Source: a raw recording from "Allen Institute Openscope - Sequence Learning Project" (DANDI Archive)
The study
Head-fixed mice on a running wheel passively watch three 2 s greyscale natural movie clips (A, B, C) while two-photon imaging records four visual cortical areas at two depths each. Random-order sessions come before and after training on the fixed sequence A-B-C. The project asks whether cortical neurons come to predict a learned sequence, and whether this is common to several areas.

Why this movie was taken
It is one excerpt of many recordings, not chosen for its content, from a random-order session with no earlier training on record, 10 min in. Awake male mouse 690567, 140 days old (Cux2-CreERT2;Camk2a-tTA;Ai93, GCaMP6f in upper-layer excitatory neurons); lateromedial visual cortex (LM), 259 µm deep. Left: fluorescence, brighter when a cell fires. Right: same field as dF/F against each pixel's median in the clip, black 0% to white +130%; flickering speckle is noise. 142 frames over 59.32 s (about 0.42 s apart), each averaging 4 raw frames, so fast events are blurred; smoothed, motion-corrected; 1.21 µm per pixel. Stimuli change every 2 s from 0.8 s; grey screen starts at 2.8, 8.8, 30.8, 40.8 and 58.8 s. Mean running speed per 3 s is 14-58 cm/s, except 1 cm/s at 21-24 s.

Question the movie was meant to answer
Which cells change brightness, when, and is there any relation to clips, grey screen or running?

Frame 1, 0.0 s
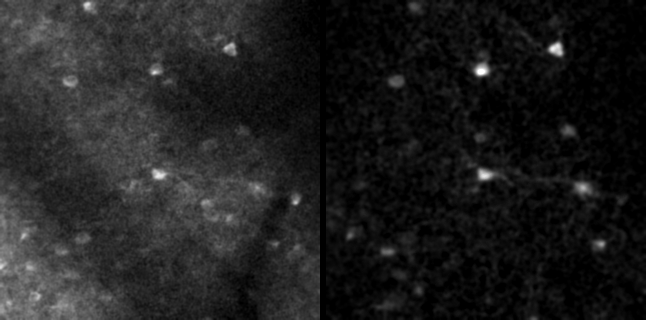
The field holds upper-layer excitatory neurons of LM, a higher visual area that receives strong input from V1 as well as feedback and running-related modulatory input. When such a neuron spikes, voltage-gated channels admit calcium, which binds GCaMP6f and brightens the soma. The signal outlasts the spikes by several hundred milliseconds, so each frame reports recent firing rather than single spikes. The experiment asks which cells respond to particular clips. With no training on record, this excerpt should give a baseline rather than evidence of learned prediction.

At the start, a sparse subset is active while the mouse runs and clip C, which began 1.2 s earlier, is showing. Two somata in the upper part of the field and one near the centre stand well above their own medians, with a fourth, more diffuse cell less elevated and several others only weakly so. Thin processes, probably dendrites, are also raised beside the central cell and toward the fourth, suggesting that calcium has risen beyond the soma, although which cell owns the longer one is unclear. Other somata, such as the one beside the dark, probably vessel-shadowed strip, are bright in raw fluorescence but near their medians, so their brightness reflects resting indicator level or sustained activity. One frame cannot separate clip drive from running or spontaneous firing.

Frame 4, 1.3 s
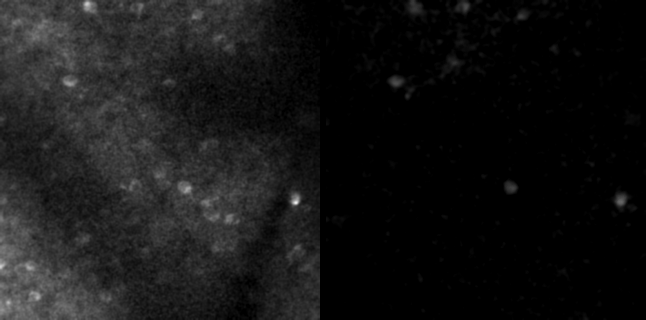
Activity passes to a different few neurons rather than staying with one group, as expected of sparse firing in upper-layer cortex. The cells active at the start fade within about 0.4 s and are nearly back to their medians by 0.8 s, so they probably stopped or sharply reduced firing while calcium was cleared and GCaMP6f released it. As they fade, a round neuron beside the central cell flares by 0.4 s, with short stubs of proximal dendrite also raised, then declines through 1.3 s, which suggests a brief burst. The upper-left cell peaks at 0.4-0.8 s and then weakens.

Both rises precede the stimulus change at 0.8 s, so that change did not trigger them; late content of the previous clip, running or spontaneous input could have. After the change, the cell beside the vessel shadow brightens, as do a few somata at the upper edge, although one of these was already rising at 0.8 s. These are candidates for clip-onset drive, but one transition cannot establish it.

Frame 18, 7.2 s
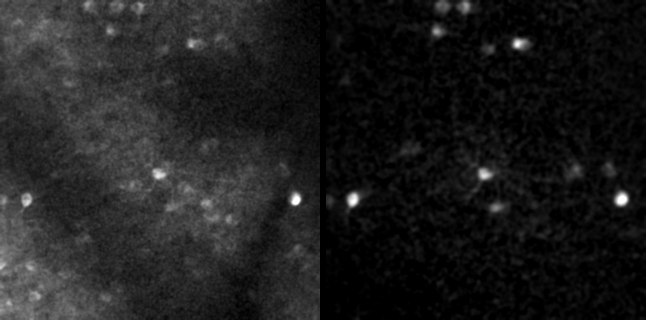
Firing continues to pass between small groups, and grey screen does not silence them. A lower-left neuron and one at the left margin rise from 2.1 s and are strong by 2.5 s, so they fire late in clip A and mostly decay through the grey period (2.8-4.8 s). A right-central neuron instead appears at 3.4 s, about 0.6 s into grey. From 3.8 s the cell beside the vessel shadow flares far above its earlier level, with branching dendrites lit by 4.2 s. Strong bursting, with back-propagating spikes opening dendritic calcium channels, is the likely cause. The dendrites fade by 5.0 s while the soma stays bright, probably because thin processes clear calcium faster and the soma may still be firing. This burst starts about 1 s after clip A ends, so it is not clip-onset drive; a delayed offset response or internal input could explain it.

At 6.3 s four upper neurons are active together, late in the next showing of A, though quiet at 5.0 s, so they may share input from late content of that clip. By 7.2 s most dim while one stays strong. A central neuron and one near the left margin are now bright, 0.4 s after the change to C. The mouse ran throughout, so running alone cannot explain which cells take turns.

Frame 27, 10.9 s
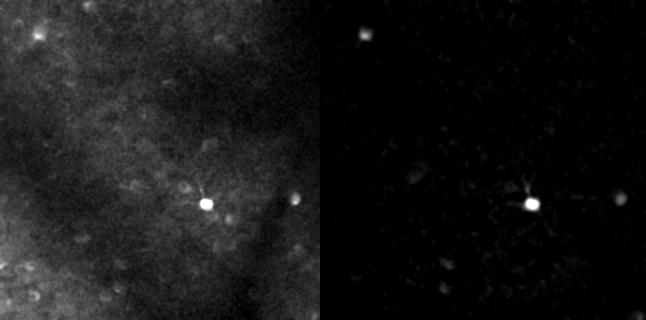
Clip C now recruits neurons that fired at the same phase when it was showing at the start of the movie. At 7.6 s the central neuron and the left-margin and vessel-side cells are still active, joined by a neuron below and beside the central one. At 8.0 s, 1.2 s into C, the central neuron and an upper-right one are strong, as both were at 0.0 s. By 8.4 s the cell lying between the central pair flares, lighting dendrites that radiate from its soma, probably a strong burst that carries calcium into them; it also flared at 0.4 s, again 1.6 s into C. Two passes in the same order fit clip-locked drive better than spontaneous firing.

After grey begins at 8.8 s, most of these somata decay over about a second as calcium clears. The right-central neuron that appeared early in the first grey nevertheless brightens again at 9.3-9.7 s, and a branched process in the lower-left corner lights briefly. By 10.1 s little is active beyond the dimmed vessel-side cell, which does not burst this time.

At 10.9 s, as clip B begins, the neuron recruited at 7.6 s flares with its proximal dendrite and an upper-left cell is bright. Both were already clearly raised at 10.5 s, so their firing began in grey rather than with the change.

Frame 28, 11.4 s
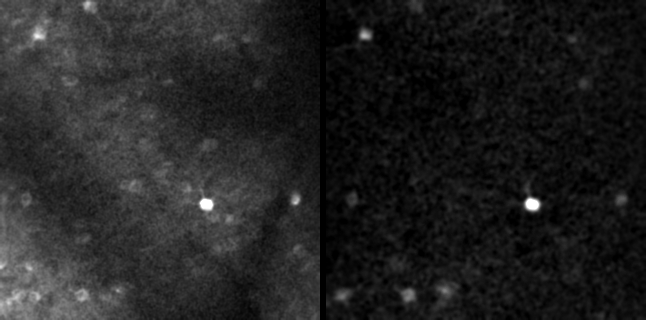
The clip that replaced grey at 10.8 s now has a wider set of neurons active. Three lower-left somata rise above their medians by 11.4 s, joined more weakly by a left-margin cell and cells toward the upper right and top edge. Only one of the three was clearly near its present place and faintly raised at 10.9 s. Recruitment about 0.6 s after the change fits visual drive from the clip's opening, spread by neurons with different latencies, though one transition cannot prove it.

Fluorescence also rises slightly across the tissue between somata, which could be shared activity in neuropil axons and dendrites. A small shift in imaging depth or overall brightness in the running mouse could mimic this and weak somatic gains.

The strongly bursting central neuron stays bright while its dendrite dims, as the vessel-side cell's dendrites did earlier. The upper-left cell persists, and the vessel-side cell is little changed.

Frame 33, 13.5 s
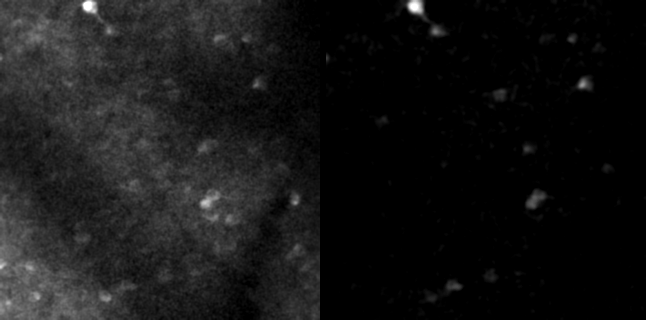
Firing passes from the group active in the clip's opening to one strongly bursting neuron, then to another small set. The three lower-left somata mostly fade by 11.8 s and the upper-left cell by 12.6 s, so that recruitment was brief.

At 12.6 s the top-edge neuron, only faintly active before, flares and lights branching dendrites far across the upper field. Back-propagating spikes opening dendritic calcium channels could explain this. By 13.0 s the distal branches have largely faded, while the soma and proximal dendrite stay bright, matching the earlier bursting cells. The flare sits at the 12.8 s change from B to A; with frame averaging, late content of B and onset of A both remain possible.

The central neuron dims from 12.6 s. After the change, a neuron above it brightens briefly at 13.0 s. By 13.5 s the soma touching the central neuron, the one that flared at 1.7 s rather than the burster of 8.4 s, is modestly active, and an upper-right soma has strengthened. Both had also risen 0.7-0.9 s into an earlier showing of A (1.7 and 5.5 s respectively), so clip drive is plausible. The diffuse tissue rise has subsided, from neuropil activity falling or the image plane resettling.

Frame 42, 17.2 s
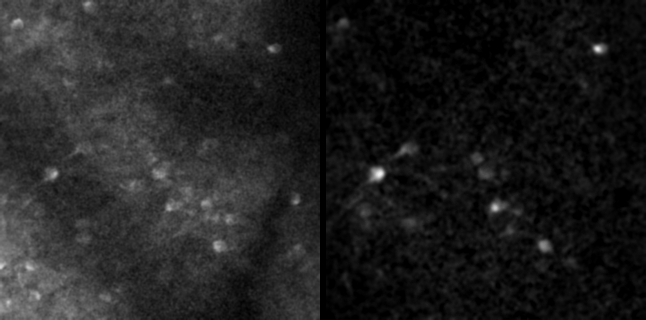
Firing drops to a low point late in clip A, then new small groups take over after each change. By 14.3 s the top-edge neuron has dimmed and the central pair has nearly returned to its medians, so their firing had probably slowed or stopped while calcium cleared. An upper neuron brightens at 14.7 s, 1.9 s into A, the phase at which it peaked at 6.7 s. After the 14.8 s change to another A, a neuron below and left of centre, weakly raised before, strengthens by 15.1 s with another below it.

A left-side neuron flares by 16.0 s, dims by 16.8 s and is bright again at 17.2 s, suggesting two firing bouts. The neuron below and left of centre also drops out and returns at 16.8 s as clip B begins, so it fires at the openings of two different clips. An upper-left neuron's flare at 16.8 s is brief.

Diffuse signal rises slightly at 15.1 s, for a single frame, and by about 10% at 17.2 s, early in B. The larger rise repeats the one early in B at 11.4 s, whereas A gave no sustained rise at 13.5 or 15.6 s. Visually driven neuropil that depends on clip content fits this better than a focus shift, though two showings of B cannot settle it.

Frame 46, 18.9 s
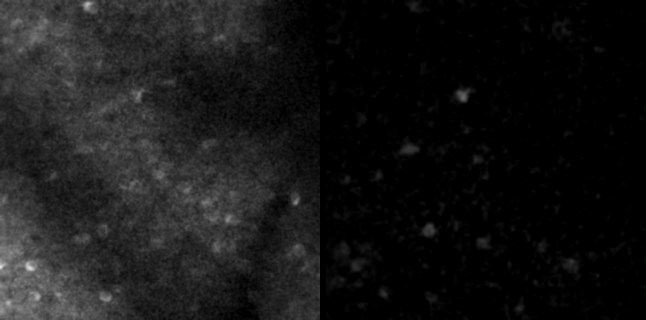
Firing passes between neighbouring cells while activity across the wider tissue falls. The left-side neuron dims from its second bout by 18.1 s. The neuron just above it, already rising at 17.2 s, flares with a thick proximal process at 17.7 s. This process fades before the soma, the same order as in earlier bursts. Their offset peaks suggest preferences for different moments of the clip, though one pass cannot show that, and nothing here shows that one drives the other. The upper-right soma decays over about a second, while a central neuron peaks at 18.1 s.

By 18.5 s, late in the clip, a lower-left neuron brightens and then weakens. At 18.9 s an upper-central soma appears with short process stubs, just after the 18.8 s change, too close to separate onset drive from late content.

Diffuse fluorescence drops by 18.5 s and further by 18.9 s, probably from quieter neuropil. A depth shift could also lower it and bring different somata into focus, so these weaker new signals are uncertain.

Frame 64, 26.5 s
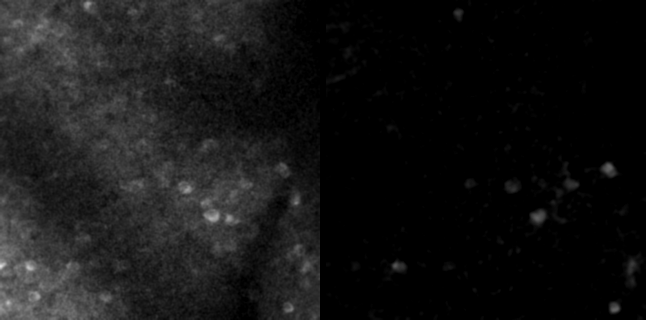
LM repeats its response to clip B while the mouse runs, then answers B weakly around a pause. In the second consecutive B (18.8-20.8 s), the neuron with the thick process rises again about 1 s in, as at 17.7 s, a lower-right neuron does likewise, and diffuse signal rises about 6%. In the third B (20.8-22.8 s), which overlaps the near-stationary stretch at 21-24 s, these cells stay near their medians and diffuse signal rises only about 2%. Running raises visual responses of V1 pyramidal neurons [PMC5030095], so lower gain at rest would fit; repetition could also explain one weak trial.

One lower-left neuron nevertheless fires unusually strongly. It brightens at 19.8 s, flares by 20.6 s, before that stretch, and lights dendrites again at 21.5 and 23.1 s, so it bursts repeatedly; the soma stays intense until 24.0 s and is nearly back by 25.2 s. Because it began early, slowing need not have triggered it, but it shows that firing can continue at rest.

A second lower-left neuron bursts at 22.7 s, late in B, as at 12.6 s. In clip C, the upper-right neuron flares at 24.0 s and the middle central one at 24.4 s, the order seen in both earlier showings of C. Three neurons right of centre are active at 25.2 s, but two were already bright by 24.8 s; only the third rises with A. By 26.5 s firing has shifted toward the vessel side.

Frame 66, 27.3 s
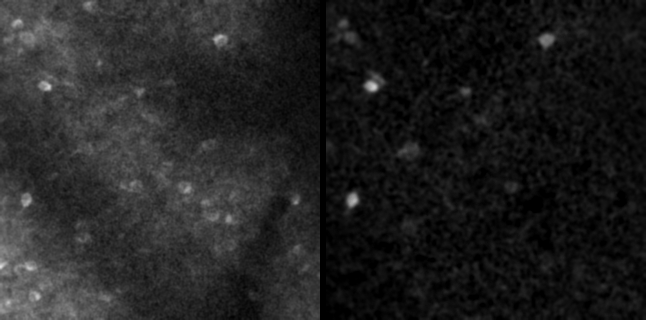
Around the 26.8 s change from clip A to B, firing moves from the vessel-side and right-central neurons to a mostly different set in the upper left. Four neurons there are clearly active by 26.9 s, three of them closely grouped. One of the three also flared at the earlier A-to-B change at 16.8 s, so late A, early B or their succession could drive it. Two of the three weaken by 27.3 s and the third is nearly gone, so their firing was probably brief. The fourth strengthens, with a short adjoining process, while a left-side neuron and an upper-right neuron flare.

This second wave comes about 0.5 s after the change, a plausible latency for drive from the clip's opening. Yet none of its three cells was comparably active at this phase in the four earlier showings of B, so any such drive is unreliable from trial to trial; running, now fast, or internal state could contribute. A central neuron peaks at 26.9 s and then falls, as the vessel-side cell fades.

Diffuse tissue signal rises by 27.3 s, as it did early in each earlier B, though only weakly around the running pause. Its return with this clip favours visually driven neuropil over chance depth shifts.

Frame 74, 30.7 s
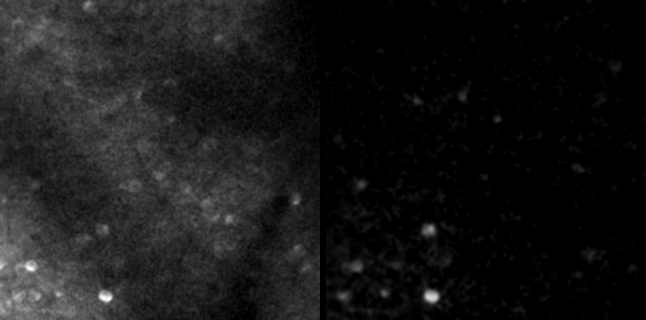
Two showings of clip B in succession (26.8 and 28.8 s) bring the same neurons back at the same phase. The upper-right neuron peaks at 27.8 s and fades by 28.6 s, as does the left-side cell, and neither returns in the second showing. A lower-right neuron does, at 27.8 and 29.9 s, about 1 s into each B, as at 19.8 s.

At 28.6 s two lower-left neurons and a small upper-central one are active, then dim around the 28.8 s change. A neighbouring upper-central neuron flares at 29.0 s with thin processes on either side, probably dendrites; these fade by 29.4 s while the soma stays bright. By 30.3 s the upper of the two lower-left neurons and the small upper-central cell are active again; the lower one brightens sharply by 30.7 s. The upper lower-left neuron also fired late in B at 18.5 and 20.2 s, and the lower one at 12.6 and 22.7 s, but neither did so late in A or C. Their timing therefore fits drive by late content of B better than internal timing.

Diffuse signal rises early in each B and falls at 28.6 and 30.7 s. In both late frames the lower left keeps more signal than the rest, as it did late in earlier showings of B; this repetition points to local neuropil or cell activity rather than a chance change of depth.

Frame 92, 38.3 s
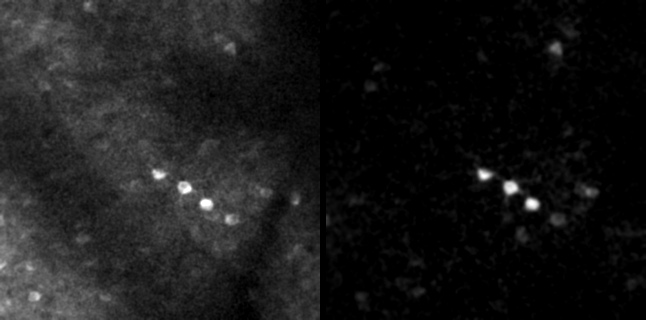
Grey screen leaves LM sparse, then three successive showings of clip C drive three neighbouring central neurons in a repeating order. The lower-left pair fades by 32.0 s. In grey the right-central neuron brightens at 31.1-31.6 s, as it did early in the two earlier grey periods, which suggests a response to grey onset. The pair does not return in C, consistent with drive by late content of B.

In the trio, the lower-right neuron peaks about 1.0-1.3 s into each C (34.1, 35.8 and 37.9 s), the upper-left one at 1.3-1.5 s (34.1, 36.2 and 38.3 s), and the middle one last, at 1.7-1.8 s (34.5 and 36.6 s); at 38.3 s it is rising again and all three are strong. A thin process beside the lower-right cell at 35.8 s is probably a dendrite. The same cells fired around these phases of C at 0.0-0.4 and 8.0-8.4 s, except that the lower-right one was not up at 0.0 s. Their apparent alternation is thus a sequence locked to the clip: shared visual input with staggered tuning fits, and recurrent excitation could contribute. A focus shift or running would not restart it every 2 s. An upper neuron adds a bout early in each C (33.7, 35.3 and 37.4 s).

Diffuse signal is low in grey, rises by 33.2 s, 0.4 s after C begins, and declines late in each C.

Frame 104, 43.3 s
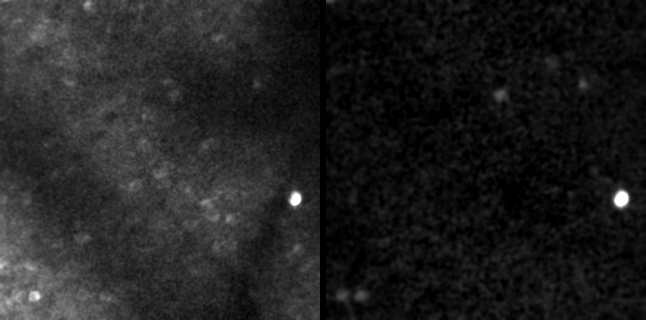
Grey screen from 40.8 s again thins LM activity without silencing it, and the vessel-side neuron bursts in grey for a second time. Its soma and one dendrite are raised by 41.7 s. By 42.1 s the soma is intense and several branches are lit, as at 4.2 s; by 43.3 s the branches have faded while the soma stays bright. Both bursts began about 1 s into a grey that followed clip A. The grey periods after C (8.8 s) and B (30.8 s) brought none, nor did A followed directly by another clip. A delayed response to the offset of A into grey, dependent on the preceding image, would fit, but two bursts could still be chance.

Before grey, the central trio declined after the 38.8 s change to A, and a neuron just below it, also active in A at 15.6 and 25.7 s, peaked at 39.5-40.0 s. Several upper neurons were active by 40.4-40.8 s, late in A; at least three of them had fired late in A at 6.3-6.7 s. Most were gone by 41.7 s. The trio's upper-left member returned at 41.2 s with a neighbour and a lower-left neuron, showing that it can fire without clip C.

Diffuse signal rose briefly at 39.1 s and then fell within A, stayed low in grey, and rose at 43.3 s with clip B, strengthening the case for visually driven neuropil that depends on the clip.

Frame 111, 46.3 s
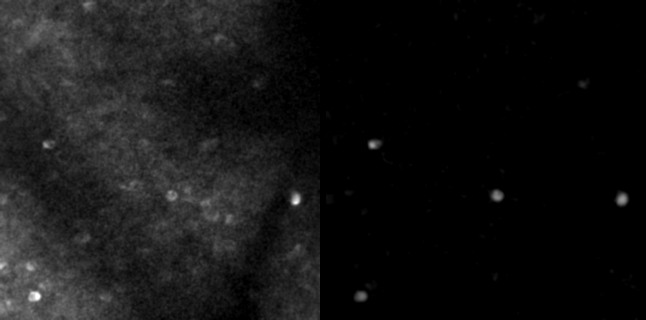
The vessel-side neuron winds down slowly while other neurons fire at clip phases where they fired before. Its soma stays at the display ceiling until 44.6 s, then dims gradually through 46.3 s, straddling the 44.8 s change from B to A. GCaMP6f usually decays faster after a few spikes, so firing probably tapered, or the large calcium load took longer to clear.

The small upper-central neuron peaks at 44.2 s, 1.4 s into B, and the lower-left neuron below and left of centre follows at 44.6 s. Both did so late in B at 28.2-28.6 and 30.3 s, so this is a further return to the same part of the clip. After the change to A, the upper-right neuron strengthens by 45.4 s, 0.6 s in, as it did in nearly every earlier showing of A; it was also weakly active early in B. Another lower-left neuron starts a second bout that peaks near 45.9 s. A left-side and a central neuron appear at 46.3 s; the left-side one also fired late in the preceding A, at 40.4 s.

Diffuse signal falls by 44.6 s, though less in the lower left, and is low at 45.4 s, 0.6 s into A. Earlier showings of A were also at or below their starting level by this point, whereas B raised it, so clip content explains this better than a missing onset response.

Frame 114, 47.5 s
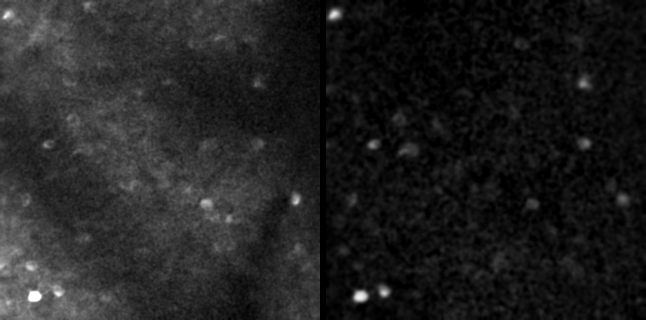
The 46.8 s change from clip A to B marks another handover, from a few neurons to a wider set. A ring-shaped upper-left neuron and a top-central one flare at 46.7 s; the ring reflects GCaMP6f filling cytoplasm around a dimmer nucleus. The top-central cell also fired late in A at 6.7, 14.7 and 40.8 s, so late content of A is its likelier drive; the ring-shaped cell's trigger stays open. The first largely fades by 47.1 s and the second by 47.5 s, so their firing was brief. The left-side neuron peaks at 47.1 s as the central one fades.

By 47.1 s a top-left corner neuron and two upper-right neurons are active and remain so at 47.5 s. The corner cell was not comparably active in earlier showings of B, and one of the upper-right pair usually fires early in A, so their link to B is uncertain. The lower-left neuron, low at 46.7 s, starts a third bout and is intense by 47.5 s, joined by its neighbour. The vessel-side cell keeps dimming.

Diffuse signal rises by 47.5 s, as early in nearly every previous B and unlike in A after 44.8 s, so it follows clip content. The tissue stays in register to well under a micrometre in the plane, so lateral motion does not explain the changes.

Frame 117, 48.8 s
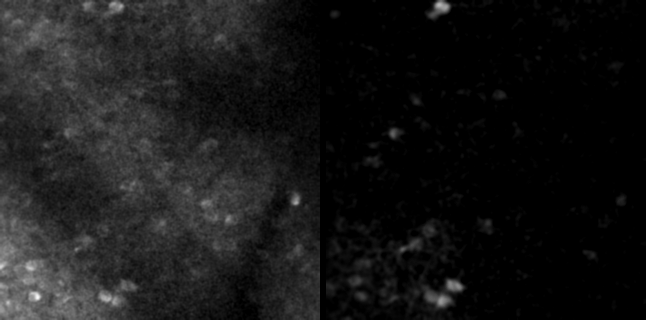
Late in this showing of clip B, LM firing passes to new small groups, some of them regulars of this phase. The upper-right neurons fade by 48.0 s and the top-left corner cell by 48.4 s. The lower-left neuron stays intense to 48.0 s, then falls close to its median by 48.8 s, ending its third bout. The neuron beside the left-side cell that had the thick process at 17.7 s peaks at 48.0 s, 1.2 s into B, close to its usual time.

By 48.4 s two adjoining top-edge somata, a bottom neuron and another above it flare together. The last fades within about 0.4 s; it has now fired late in nearly every B except the one around the running pause. The top-edge pair persists and a partner beside the bottom neuron strengthens. All four were up before the 48.8 s change, so late content of B fits better than onset drive.

Diffuse signal drops sharply by 48.8 s but stays raised in the lower left. The same unevenness appeared in the last frame of each earlier B, which favours a local, visually timed neuropil response over tissue tilt, although faint new somata within that patch remain uncertain.

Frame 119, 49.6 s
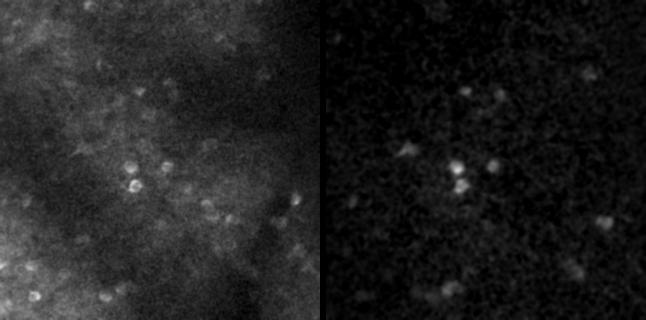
Clip B begins again at 48.8 s and recalls some of its usual neurons in two steps. An upper-central neuron flares by 49.2 s, as it did early in B at 29.0-29.4 s, then dims, while its right-hand neighbour, already faintly raised at 48.8 s, is still modestly active. By 49.6 s two adjoining neurons left of centre are strong, with a third beside them, an angular soma tapering into a process farther left, and a neuron just below the vessel-side cell. All were close to their medians at 49.2 s. The upper of the adjoining pair and the angular, process-bearing cell also rose about 1 s into B at 19.8 and 29.9 s, so drive by this part of the clip is likely for them. The pair's lower member is much stronger than in earlier showings, so responses vary from trial to trial.

The late-clip group ends unevenly: the top-edge pair is nearly gone by 49.2 s, while the upper bottom neuron fades more slowly.

Diffuse signal rises across most of the field and the lower-left excess seen at 48.8 s evens out. Both happened in the other showings of B, so neuropil following the clip is a better explanation than tilt or a depth shift.

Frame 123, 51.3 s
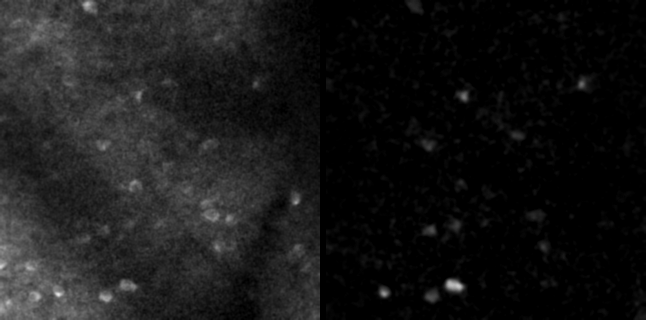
LM firing passes on within clip B, then to another set around the 50.8 s change to A. Of the pair left of centre, the upper neuron dims as the lower one peaks at 50.1 s, then fades while a neuron below and left of them, raised at 50.1 s, flares at 50.5 s. This last cell has fired at that late phase of B throughout the movie, so the relay suggests staggered tuning to the clip's content, though the frames cannot show who drives whom. Late in the clip, two upper-central neurons, a top-edge pair and several lower-left somata also rise.

At 50.9 s an upper-central neuron, a left-side neuron with a long thin process (probably a dendrite) and a lower-right neuron flare. All dim by 51.3 s, the process fastest; frame averaging leaves onset drive and late-clip input open. The upper of the two bottom neurons then becomes intense, but it was already moderately active late in B and was not driven this way in most earlier showings of A. The upper-right neuron that favours early A is modestly raised again.

Diffuse signal falls at 50.5 s, least in the lower left, recovers slightly, then drops 0.5 s into A. The same drop followed the onset of A at 45.4 s and earlier, so the diffuse response depends on the clip, not on change itself.

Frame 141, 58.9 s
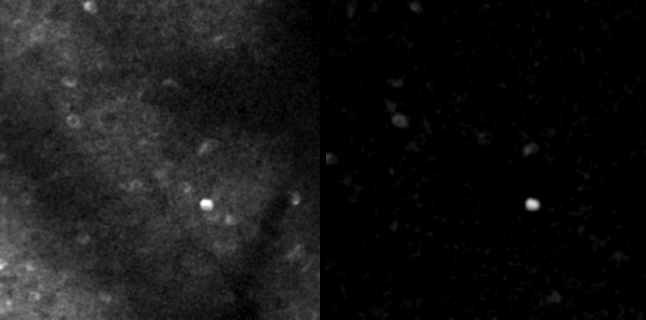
Bursts keep changing hands up to the final grey screen, the strongest in clip A. The top-edge neuron fires at 52.2 s and then far more strongly at 55.5 s, 0.7 s into the next A, lighting dendrites across the upper field; a neighbouring top-edge cell, an upper-central cell and an adjoining pair to its right flare with it. It was quiet in most earlier showings of A, so the clip alone is not sufficient.

Clip C between them (52.8-54.8 s) recalls the central trio in its usual order, lower-right at 53.9 s, upper-left at 54.3 s and middle at 54.7 s, though less strongly. In the last C only the lower-right member flares, by 57.6 s with branching dendrites, while the other two stay near their medians, so the sequence is not obligatory. By 58.9 s its dendrites have faded but the soma stays bright; grey is only 0.1 s old, so this is carry-over.

Other single cells include one at the left margin late in A (52.6 s, as at 2.5 s), an upper-left cell with a long process 0.3 s into A (55.1 s), and the upper-central cell, which peaks at 56.0 s. The mouse runs throughout, so clip content or internal input better explains their turns.

Diffuse signal is low late in A (52.6 and 56.4 s) and by 58.5 s in C, and higher early in C (53.4 and 57.2-57.6 s) and at the opening of A (55.1 s). This continues the clip-locked pattern.

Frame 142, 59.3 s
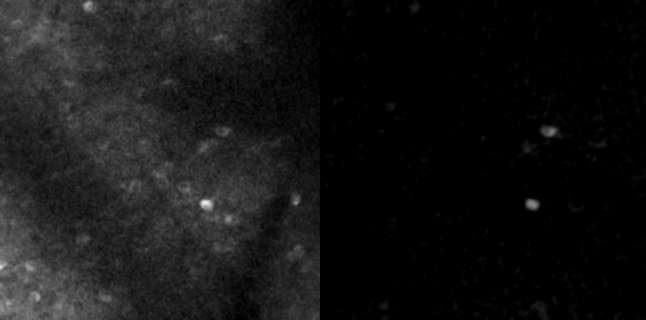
In the first half-second of the final grey screen, LM sheds most of its remaining clip activity while one neuron that favours grey starts to fire. A right-central soma, indistinguishable from background at 58.9 s, is clearly raised by 59.3 s, with a short tapering stub that is probably proximal dendrite. It is the soma that rose about half a second into grey at 3.4, 9.3-9.7 and 31.1-31.6 s, and weakly at 41.2 s, so it has now responded in all five grey periods and never comparably at clip onsets. A response to the change from movie to grey, such as clip offset, the uniform screen or its luminance, therefore fits better than spontaneous firing. The preceding clip was A, B or C, so its offset response is not specific to one of them.

The strongly bursting central neuron dims but stays well above its median, so its firing has probably slowed or stopped while calcium clears. The ring-shaped left-side neuron and its weaker neighbours, only modestly raised at 58.9 s, are nearly back to their medians. Diffuse signal stays low, as in earlier grey periods, consistent with neuropil losing visual drive.

